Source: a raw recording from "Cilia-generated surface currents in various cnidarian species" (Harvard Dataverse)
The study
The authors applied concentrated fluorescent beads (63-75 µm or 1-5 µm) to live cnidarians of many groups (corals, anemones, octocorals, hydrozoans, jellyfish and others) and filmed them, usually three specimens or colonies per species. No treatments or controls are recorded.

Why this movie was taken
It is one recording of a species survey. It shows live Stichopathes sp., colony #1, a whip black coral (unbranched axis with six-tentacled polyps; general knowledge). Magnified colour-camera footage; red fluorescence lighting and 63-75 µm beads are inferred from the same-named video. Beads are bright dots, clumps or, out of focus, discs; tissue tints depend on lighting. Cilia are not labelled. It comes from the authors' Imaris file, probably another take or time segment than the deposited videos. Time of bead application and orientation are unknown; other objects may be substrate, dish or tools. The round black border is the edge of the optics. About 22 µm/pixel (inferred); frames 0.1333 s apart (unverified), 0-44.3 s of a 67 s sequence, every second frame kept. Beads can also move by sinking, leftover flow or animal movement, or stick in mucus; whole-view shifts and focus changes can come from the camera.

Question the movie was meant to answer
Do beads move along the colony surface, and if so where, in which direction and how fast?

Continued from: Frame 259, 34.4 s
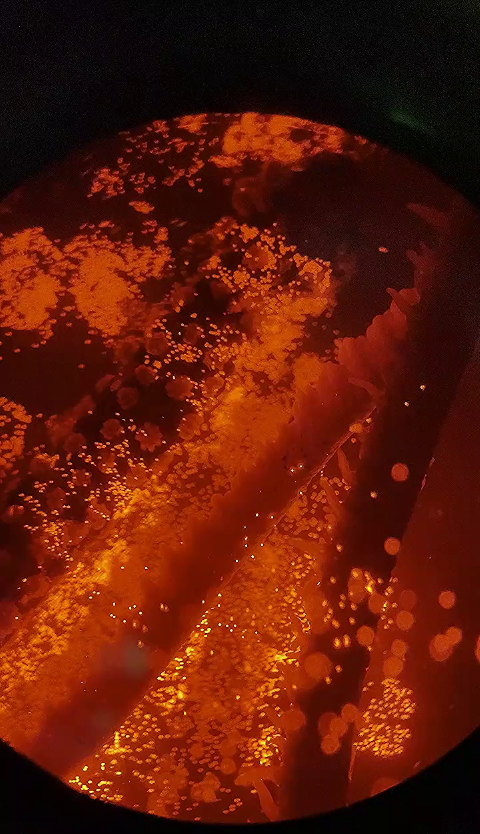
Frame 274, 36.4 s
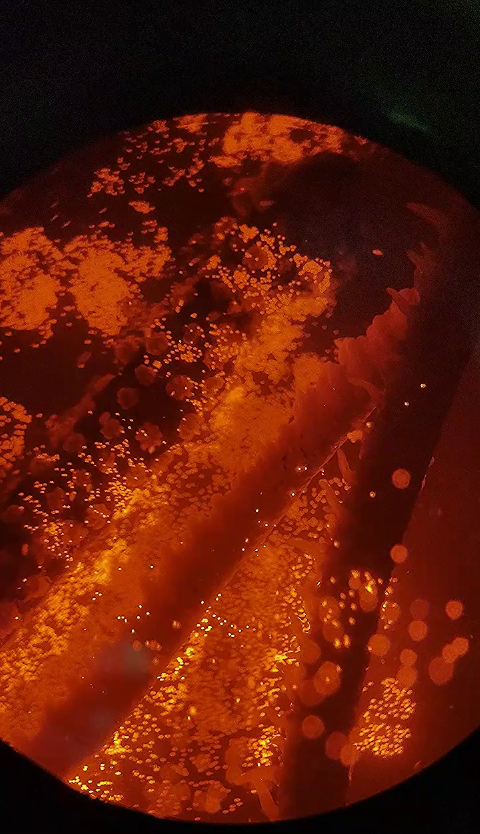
Water beside the dark strand now drifts as a broad, coherent stream. Most blurred beads, both over its stem and well beyond its smooth edge, move outward and away from the convergence. Their speed broadly rises in that direction, from about 0.1 mm/s near the convergence to 0.2-0.25 mm/s lower down (inferred scale and timing). A current pumped by tentacle cilia should weaken away from tissue, yet distant beads move similarly, so bulk flow is the simpler explanation for this outer stream.

The surface stream on the diagonal strand is thinner but still directed. Seven beads near its smooth edge move toward the convergence, two of them at 0.33-0.35 mm/s, against four creeping back at under 0.1 mm/s. Fewer sharp beads now lie along that edge, probably because many have been carried off toward the convergence. Beads crossing the gap at 0.1 to 0.2 mm/s partly replace them.

On the outer side, water approaches the diagonal strand at 0.3 to 0.45 mm/s and carries beads over it toward the gap, against the direction of the file. The group crossing the dark strand loses its formation, as shear between layers would produce. The tentacles remain still.

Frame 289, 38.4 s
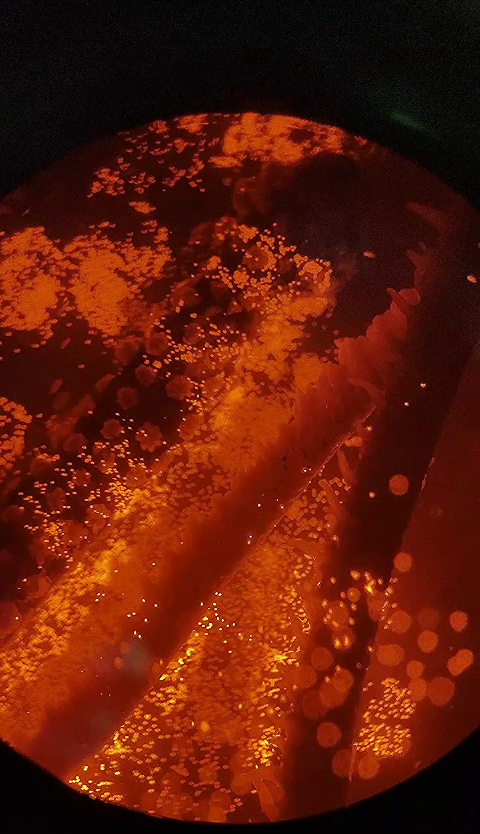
Outer water slows on one side of the colony but not on the other. Blurred beads over and beyond the dark strand still move outward and away from the convergence, at about 0.15 to 0.2 mm/s, while those nearer the convergence manage only 0.07 to 0.12 mm/s (inferred scale and timing). Beyond the diagonal strand, beads travel at up to 0.5 mm/s, and a group crosses that strand toward its smooth side at 0.25 to 0.4 mm/s. The bulk flow is therefore shifting, not simply dying away.

The surface stream keeps its direction through this shift. Six beads along the diagonal strand's smooth edge move toward the convergence at a median of 0.19 mm/s and up to 0.31 mm/s, with two creeping back. A leftover swirl would be expected to change this flow as the water around it changed, so its constancy favours transport by the tissue itself.

Sharp beads bunch beside the lower part of that edge, where arrivals across the gap meet beads carried over the strand. Some then turn along the edge and others drift away from it. The tentacles hold still.

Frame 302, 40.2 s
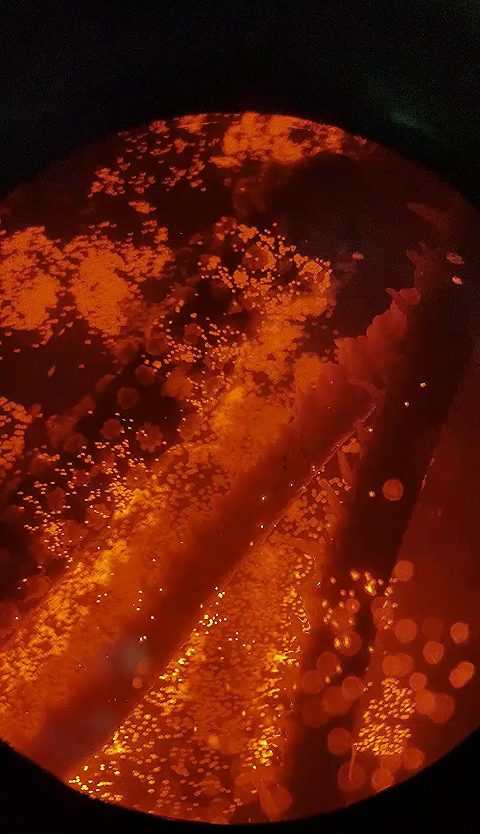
Water beside the dark strand now follows one slow, curving path, moving inward near the convergence and outward lower down. A few beads near the upper tentacles move toward the colony at about 0.15 to 0.2 mm/s (inferred scale and timing), and a blurred bead over the upper stem slants inward at about 0.1 mm/s. Lower down, beads turn along the strand and then outward, at roughly 0.15 to 0.2 mm/s. This smooth turn resembles part of a bulk swirl, since beads well away from tissue keep pace with those near it.

On the diagonal strand, the crossflow from the polyp side stays strong, with beads crossing at 0.3 to 0.4 mm/s. Beads still travel along its smooth edge toward the convergence: six move that way at a median of 0.19 mm/s and up to 0.36 mm/s, against four creeping back at less than 0.1 mm/s.

Sharp beads also keep crossing the gap from the dark strand's tentacles at 0.13 to 0.18 mm/s and collect beside that edge, so particles are gathered there before moving along it. The tentacles neither sweep nor close.

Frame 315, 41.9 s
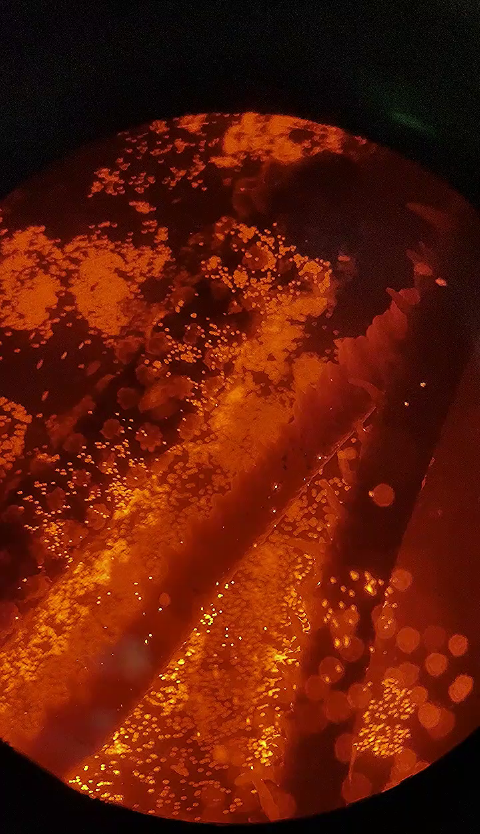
Water beside the dark strand keeps circulating slowly, but the outflow is bending to run alongside it. Beads farthest from its tentacles have mostly lost their outward drift and travel away from the convergence at about 0.2 mm/s (inferred scale and timing). Those nearer the tentacles still slant outward at roughly 0.1 to 0.15 mm/s. Higher up, a blurred bead over the stem continues inward at nearly 0.2 mm/s. A changing direction far from tissue fits a drifting bulk swirl.

The diagonal strand's smooth edge shows no such change. Nine beads move along it toward the convergence at a median of 0.14 mm/s and up to 0.25 mm/s, with one creeping back. This opposes the outer stream and continues the earlier transport, so a surface current driven by cilia is the best explanation, although the cilia are not visible.

Water still crosses the strand from its polyp side at about 0.2 to 0.3 mm/s, while beads in the gap arrive at its edge from the other direction. The tentacles and the settled patches remain still.

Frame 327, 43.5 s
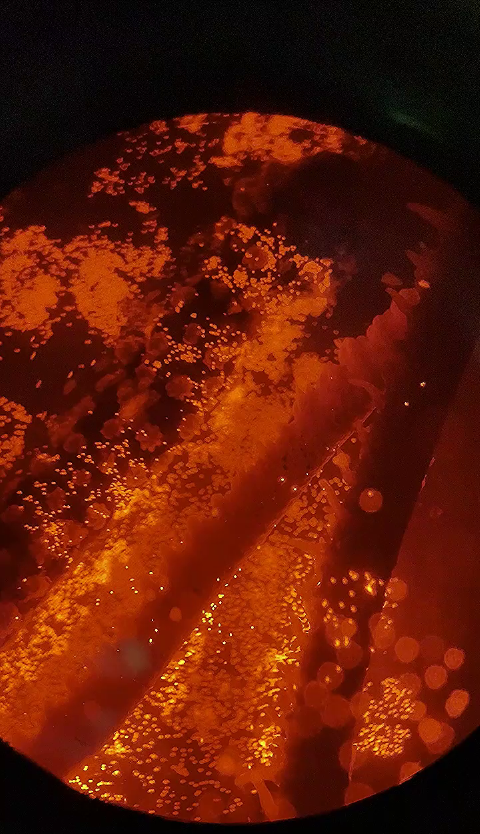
Water beside the dark strand now runs mostly alongside it, so the outflow seen lower down has nearly faded. Beads beyond its smooth edge travel almost parallel to it, away from the convergence, at about 0.15 to 0.24 mm/s (inferred scale and timing), and blurred beads nearer the lower tentacles follow at about 0.1 mm/s or less. Higher up, a bead over the stem and another near the upper tentacles still move inward, at about 0.2 to 0.25 mm/s. An outflow that fades while the tentacles hold still fits a shifting bulk swirl.

The surface stream on the diagonal strand outlasts that change. Six beads beside its smooth edge move toward the convergence, mostly at 0.1 to 0.2 mm/s and one at 0.41 mm/s, against two creeping back. Lower on the edge many points stay put, probably held by mucus or waiting in the slow water of the gap.

A blurred bead crosses the strand obliquely the other way at about 0.25 mm/s. It belongs to the bulk current that continues to pass over the whip, and its motion shows that this current does not push the file along.

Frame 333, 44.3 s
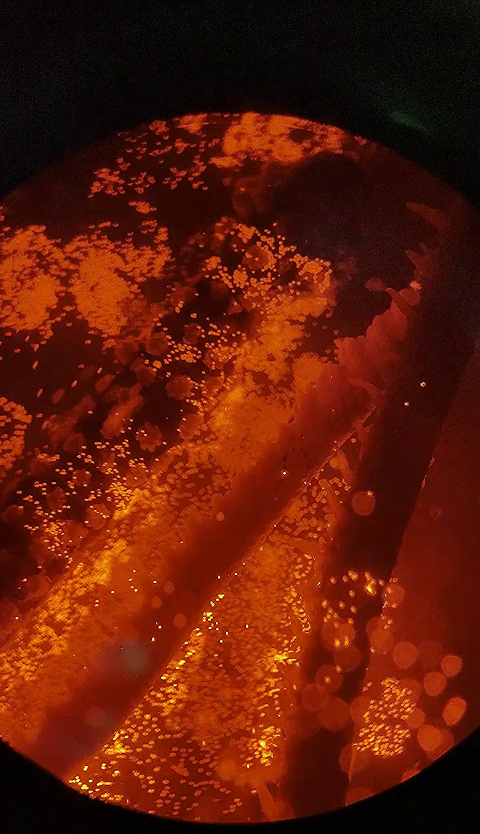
Two flows remain separate to the end of this interval. Along the diagonal strand's smooth edge, seven beads keep moving toward the convergence at a median of 0.18 mm/s and up to 0.31 mm/s (inferred scale and timing), with two creeping back. That stream has kept one direction while the water around it turned, which favours sustained pumping by the tissue, probably by cilia on the polyp-free side. No arrested-cilia or dead control was filmed, so the driver is inferred.

Beside the dark strand, water now runs alongside it, and the outward drift from the lower tentacles is gone. Blurred beads farther out hold parallel to the strand at about 0.2 to 0.25 mm/s, while those closest to it move at 0.1 to 0.15 mm/s, some edging inward. Over its upper part a large disc slants inward at about 0.23 mm/s, as does a bright body near the upper tentacles at nearly 0.3 mm/s. Losing an outflow within seconds while the tentacles hold still again fits a shifting bulk swirl with drag near surfaces.

A blurred bead still crosses the diagonal strand toward the gap at about 0.26 mm/s, and beads on the floor patch stay fixed.

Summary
*Stichopathes* bears six-tentacled polyps on one side of an unbranched whip; the other side is bare. Two lengths of whip converge here. Throughout 0-44 s, sharp beads travel along the diagonal strand's smooth, apparently polyp-free edge toward the convergence, typically at 0.1-0.2 mm/s and up to 0.45 mm/s (inferred scale and timing). Many neighbours stay put, probably settled or mucus-bound. Other beads leave the dark strand's tentacles, cross the gap at about 0.05-0.2 mm/s and join this edge. Outer water moves differently and changes: blurred beads pass at up to 0.8 mm/s, large bodies cross the tentacles around 16-20 and 24.6 s without visible capture, and from about 25 s a bulk current carries beads over the diagonal strand toward the gap, reaching 0.3-0.4 mm/s by 34-40 s. Beside the dark strand, an outflow of 0.2-0.25 mm/s at 31-36 s turns to run alongside it by 44 s. Tentacles hold their posture. A drifting bulk swirl explains the outer water; the edge stream is best explained by cilia.

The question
Yes, beads move along the colony surface. In every interval, most moving beads within about half a millimetre of the diagonal strand's smooth edge go toward the convergence; over thirty tracked beads each cover 1 mm or more, one of them about 7 mm in 23 s. Motion is fastest on the tissue side of the edge and falls to nothing, then slightly reverses, within half a millimetre into the gap. The direction stays fixed while the outer water turns and crosses the strand. Another recording of this colony shows the same movement along this edge under a different crossflow, and colony #3 also shows beads moving in one direction along its bare side. Published near-surface flow in this genus averages 0.34 mm/s, peaks higher, and runs along the polyp-free side toward the tip (PMC13319206). Which end is the tip here is unknown. Cilia are not visible, bead heights are not measured and no arrested-cilia control exists, so the driver is inferred and a small eddy may contribute. On the polyp-bearing sides, ciliary transport cannot be separated from bulk flow.

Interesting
Sharp beads along the upper part of the smooth edge fall from about 42 at the start to 16 at the end. Because beads there keep moving toward the convergence, the tissue is probably clearing itself faster than the gap resupplies it, although focus and detection may contribute. Confidence is moderate. Repeating this with cilia arrested should stop the loss.

The gap between the whips may work as a collecting cell: beads cross it from one whip's tentacles to the other's bare edge while neighbours creep back away from the convergence. I am fairly sure of the paths, less of their cause. Three-dimensional tracking around one whip and around two would show whether neighbouring whips exchange water and food.

Blurred beads accumulate beside the dark strand's lower part between 27.6 and 44.3 s. The colony's shape may create a sheltered eddy that prolongs particle contact with polyps. I am fairly sure of the accumulation, much less of its cause. Flow mapping around a live colony and an inert replica would separate shape from ciliary pumping.

